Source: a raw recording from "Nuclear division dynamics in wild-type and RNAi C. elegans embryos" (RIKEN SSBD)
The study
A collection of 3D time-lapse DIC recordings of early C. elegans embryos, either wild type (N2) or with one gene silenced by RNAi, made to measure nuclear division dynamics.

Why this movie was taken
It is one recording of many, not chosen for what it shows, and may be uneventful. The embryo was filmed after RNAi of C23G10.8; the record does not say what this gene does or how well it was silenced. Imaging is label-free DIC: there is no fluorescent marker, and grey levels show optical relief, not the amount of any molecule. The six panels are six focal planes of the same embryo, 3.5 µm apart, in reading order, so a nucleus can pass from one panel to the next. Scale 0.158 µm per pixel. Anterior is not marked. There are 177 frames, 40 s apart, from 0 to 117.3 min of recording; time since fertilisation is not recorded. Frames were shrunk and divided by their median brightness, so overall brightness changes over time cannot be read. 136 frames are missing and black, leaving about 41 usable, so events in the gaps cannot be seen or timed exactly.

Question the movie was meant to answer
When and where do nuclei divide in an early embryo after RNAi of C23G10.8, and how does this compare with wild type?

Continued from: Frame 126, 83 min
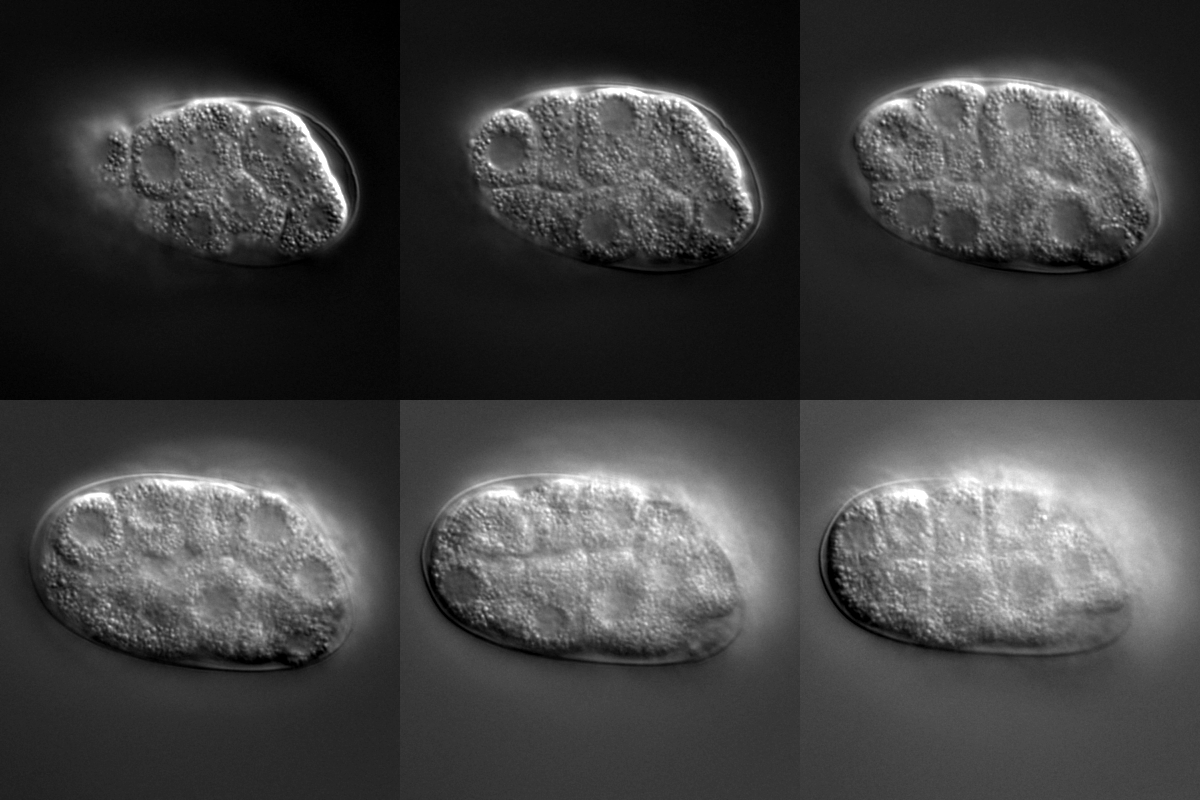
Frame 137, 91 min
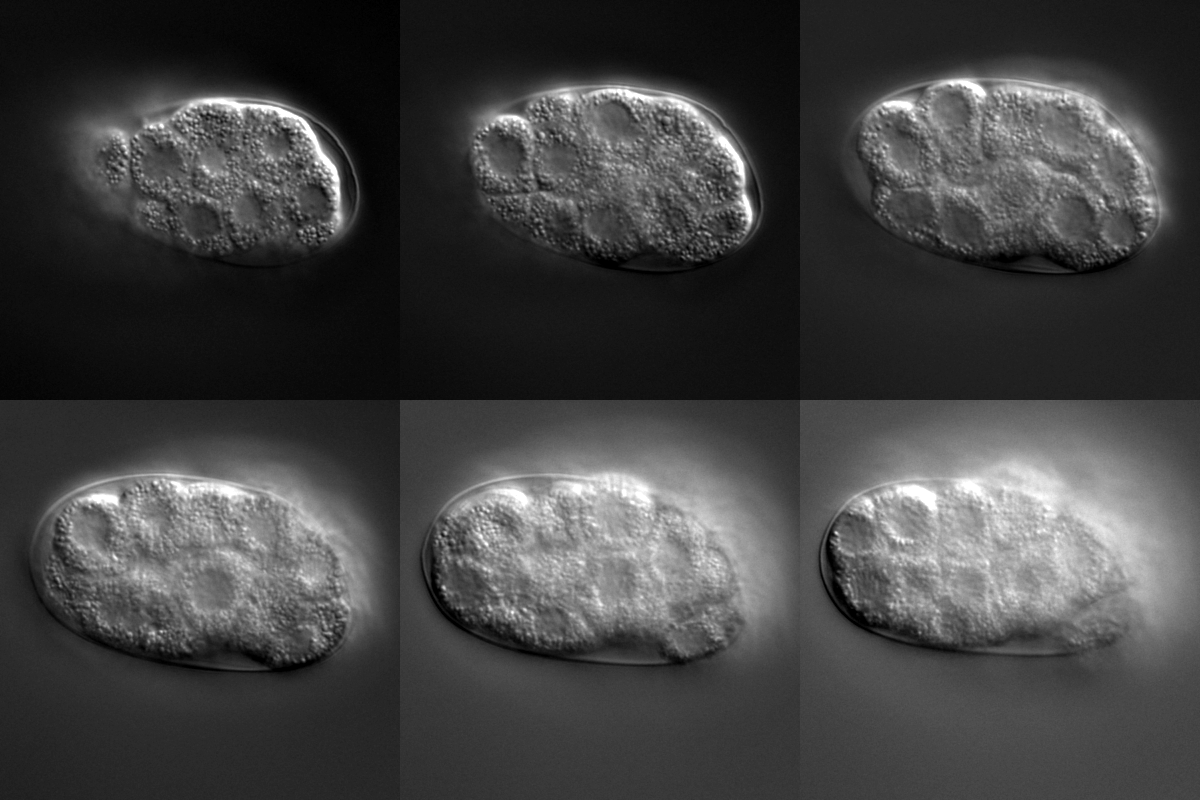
The embryo is probably gastrulating. Its ventral surface now dips inward through most planes, leaving a fluid-filled gap under the eggshell where the presumed E daughters lie. The central one keeps a large, crisp interphase nucleus deep in the middle planes, a micrometre or so further in than at 83 min, so the inward movement has been kept rather than reversed. The other presumed E nucleus is still close to the ventral surface, just behind the dip. In wild type, apical myosin constricts Ea and Ep as neighbours close over them. Here no cell has visibly covered them, so rounding or dividing neighbours could also contribute to the dip.

Ca and Cp have completed their divisions. A deep cleft split the surface of the elongated posterior cell, probably Cp, at 85 min, and now it has mostly closed between nucleated cells. Four small nuclei occupy the dorsal C region, where two large ones lay at 81 min. This comes about 25 minutes after C cleaved.

Anterior AB cells, including the close ventral pair, keep large nuclei in nearly the same places, so they have probably not divided. A rounded posterior ventral cell in the deep planes may be P4 or D.

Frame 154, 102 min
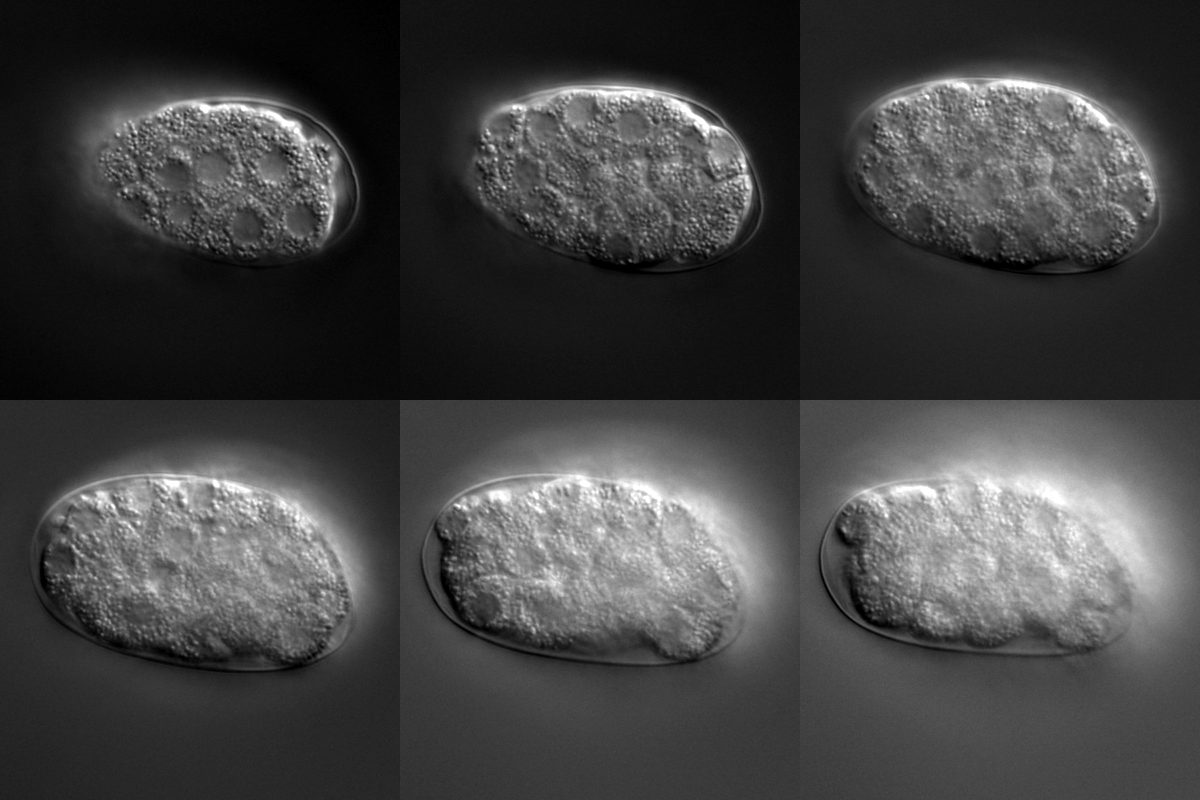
The AB lineage has probably completed most of its next mitotic round, heading toward 32 AB cells. The large interphase nuclei that filled the anterior cells at 91 min, including the deep dorsal one, have gone, and smaller, more closely spaced nuclei now line the shallower planes. Their crisp outlines indicate that many cells have already re-formed envelopes. The round itself fell in the gap. It comes roughly 28–37 minutes after the last, so the earlier pause was not an arrest. In four wild-type embryos of the same collection this cycle took about 24–28 minutes, so here it is at or beyond the slow end of the normal range.

Gastrulation has probably advanced. The ventral dip has become much shallower in the middle planes, where nucleated cells now border the surface, and the large central presumed E nucleus is no longer distinguishable. Neighbours may have closed over Ea and Ep, but cell relaxation could also smooth the dip, and mitosis or blur could hide that nucleus. A ventral notch persists deeper near the posterior.

Deep anterior cells have drawn away from the eggshell, probably through post-mitotic repacking.

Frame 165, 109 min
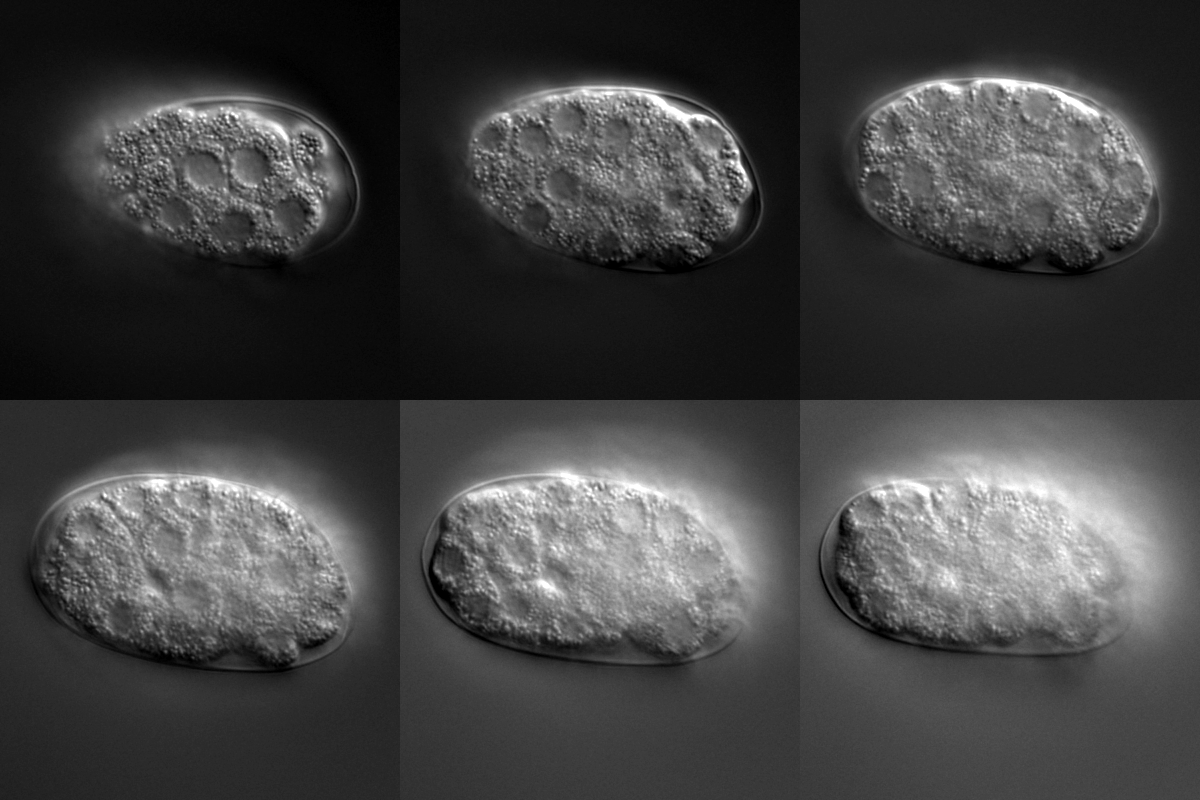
The AB cells are in interphase after their latest mitotic round, and their re-formed nuclei are growing. The nuclei lining the shallow planes keep crisp outlines and much the same places, and two neighbouring ones have enlarged against a now clear cell boundary. More round nuclei have become distinct near the anterior end. This supports the earlier reading that most of this round was over by 102 min.

The posterior is still remodelling, and one cell there has probably entered mitosis. A ventral cell, possibly D or P4, had a large, crisp nucleus at 103 min. By 104 min the outline was fading, and by 107 min the cell had rounded and bulged through several planes with only vague clear zones, one shallow and one deep. At 109 min a small lobe is set off beside a cleft while a broad clear area remains deeper, so it may be dividing along the viewing depth, although no complete membrane shows this. A granule-rich dorsal lobe is also pinching off sharply near the posterior, perhaps a C descendant in cytokinesis, although I see no nucleus in it.

The deep anterior cells have spread back against the eggshell, consistent with post-mitotic relaxation. The central ventral surface stays mostly smooth, compatible with gastrulation closure, but the internalised E cells cannot be identified.

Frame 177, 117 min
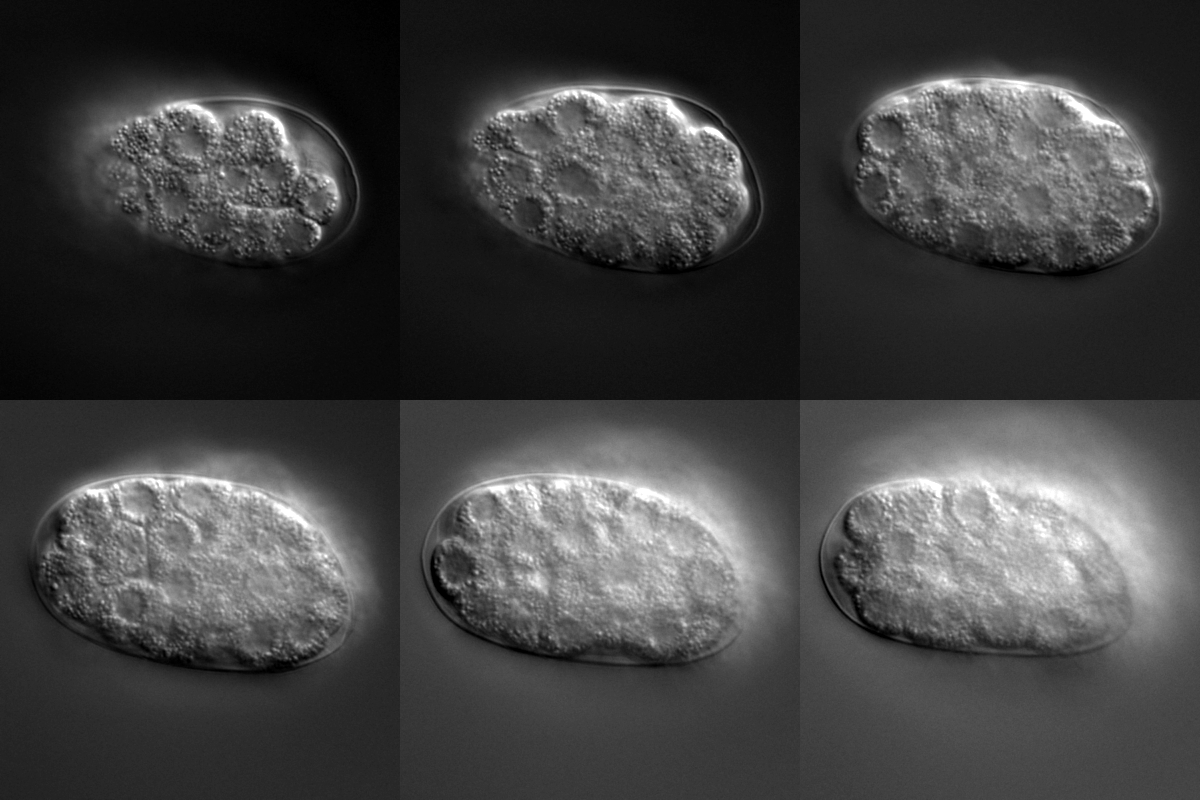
The AB lineage is still mostly in interphase, while the cells rearrange over the surface. Large, crisp nuclei now fill the deep anterior and dorsal cells, where several were blurred at 109 min, and new boundaries separate some of them. This fits continued nuclear growth after the last AB round, although nuclei could also have moved into these planes. The close pair in the shallowest plane is no longer recognisable; those cells probably moved, but division in the gap cannot be excluded.

Dorsal cells now bulge outward with clefts between them, probably through cortical rounding and shifting contacts. Posteriorly, two small, rounded cells with nuclei lie against a sharp membrane. They may include a product of the pinching dorsal lobe, but their lineage is uncertain. The posterior ventral cleft has closed in the middle planes, probably by adhesion and spreading.

As recording ends, divisions and morphogenesis show no obvious defect, but the gaps could hide modest timing changes, and silencing remains unverified.

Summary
The early *C. elegans* embryo pairs polarity-guided spindle positioning with lineage-specific cell cycles, turning one large zygote into cells of different size, timing and probable fate. Here the zygote was in late anaphase and starting to furrow at 4 min and had divided moderately unequally by 7 min. AB cleaved at about 18 min, and P1 followed by 23 min, giving a rhombic four-cell embryo. ABa and ABp cleaved at about 32 min. EMS had divided by 39 min and P2, very unequally, by 44 min. The AB descendants kept dividing in near-synchronous rounds (about 45–50, 62–65 and 91–102 min). MS and E probably divided at 53–57 min, C at about 59 min, P3 between 65 and 71 min, and both C daughters at about 83–85 min. After each division the cells rebuilt round, yolk-free nuclei and spread against their neighbours, probably by cortical relaxation and adhesion. From about 76 min a presumed E nucleus moved 5–6 µm inward and the ventral surface dipped, compatible with gastrulation. At 117 min many nucleated cells were still rearranging, but lineage names after about 12 cells are inferred.

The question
The movie answers this partly. Nuclei divided in a wild-type-like order: AB before P1 (17–23 min), ABa/ABp before EMS and P2 (31–44 min), and MS/E before C and then P3 (53–71 min). Positions also fit wild type: unequal P1 and P2 divisions, skewed AB divisions and a roughly anterior–posterior EMS division. The 4, 17–18, 31–32, 57–59 and 83–85 min frames constrain cleavage best. The first furrow to AB cleavage took 14 min, and AB to ABa/ABp another 14 min; two closely timed wild-type embryos of the same collection took about 13–15 min for each. The only timing that stands out is the last AB cycle, longer than 28 min against about 24–28 min in four wild-type embryos. Counted from the first furrow, that mitosis began after more than 87 min, against about 81–90 min in wild type. Most other divisions are only bracketed, so modest delays could be missed, and late division sites cannot be followed cell by cell. With one embryo, no recorded temperature and no proof of silencing, I see no clear defect but cannot conclude that C23G10.8 is dispensable.

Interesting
1. The AB cycle lengthened sharply. Earlier rounds were about 14–18 min apart, but the last took more than 28 min. Wild type also lengthens this cycle, to about 24–28 min, so most of the change is normal; a mild late slowing is possible but unproven, since the slowest wild-type embryo comes close. Lineage histone–GFP embryos at fixed temperature, with control RNAi and measured knockdown, would test it.

2. A presumed E nucleus moved inward (76–91 min) as a ventral dip formed (91 min), and the dip became shallower by 102 min. This could be ingression of Ea and Ep, with moderate confidence, though the second presumed E nucleus was still near the surface at 91 min and rounding neighbours could mimic the dip. Membrane, myosin and endoderm reporters would show whether E cells constrict and are covered.

3. Clefts repeatedly opened around divisions and then closed, as between ABp and P2 (25–31 min) and between the Cp daughters (85–91 min). The pattern is clear, but its cause is not. Cortical tension may rise in mitosis and fall afterward while cadherin rebuilds contacts. Imaging myosin and HMR-1, with laser cuts of the cortex, would test this.

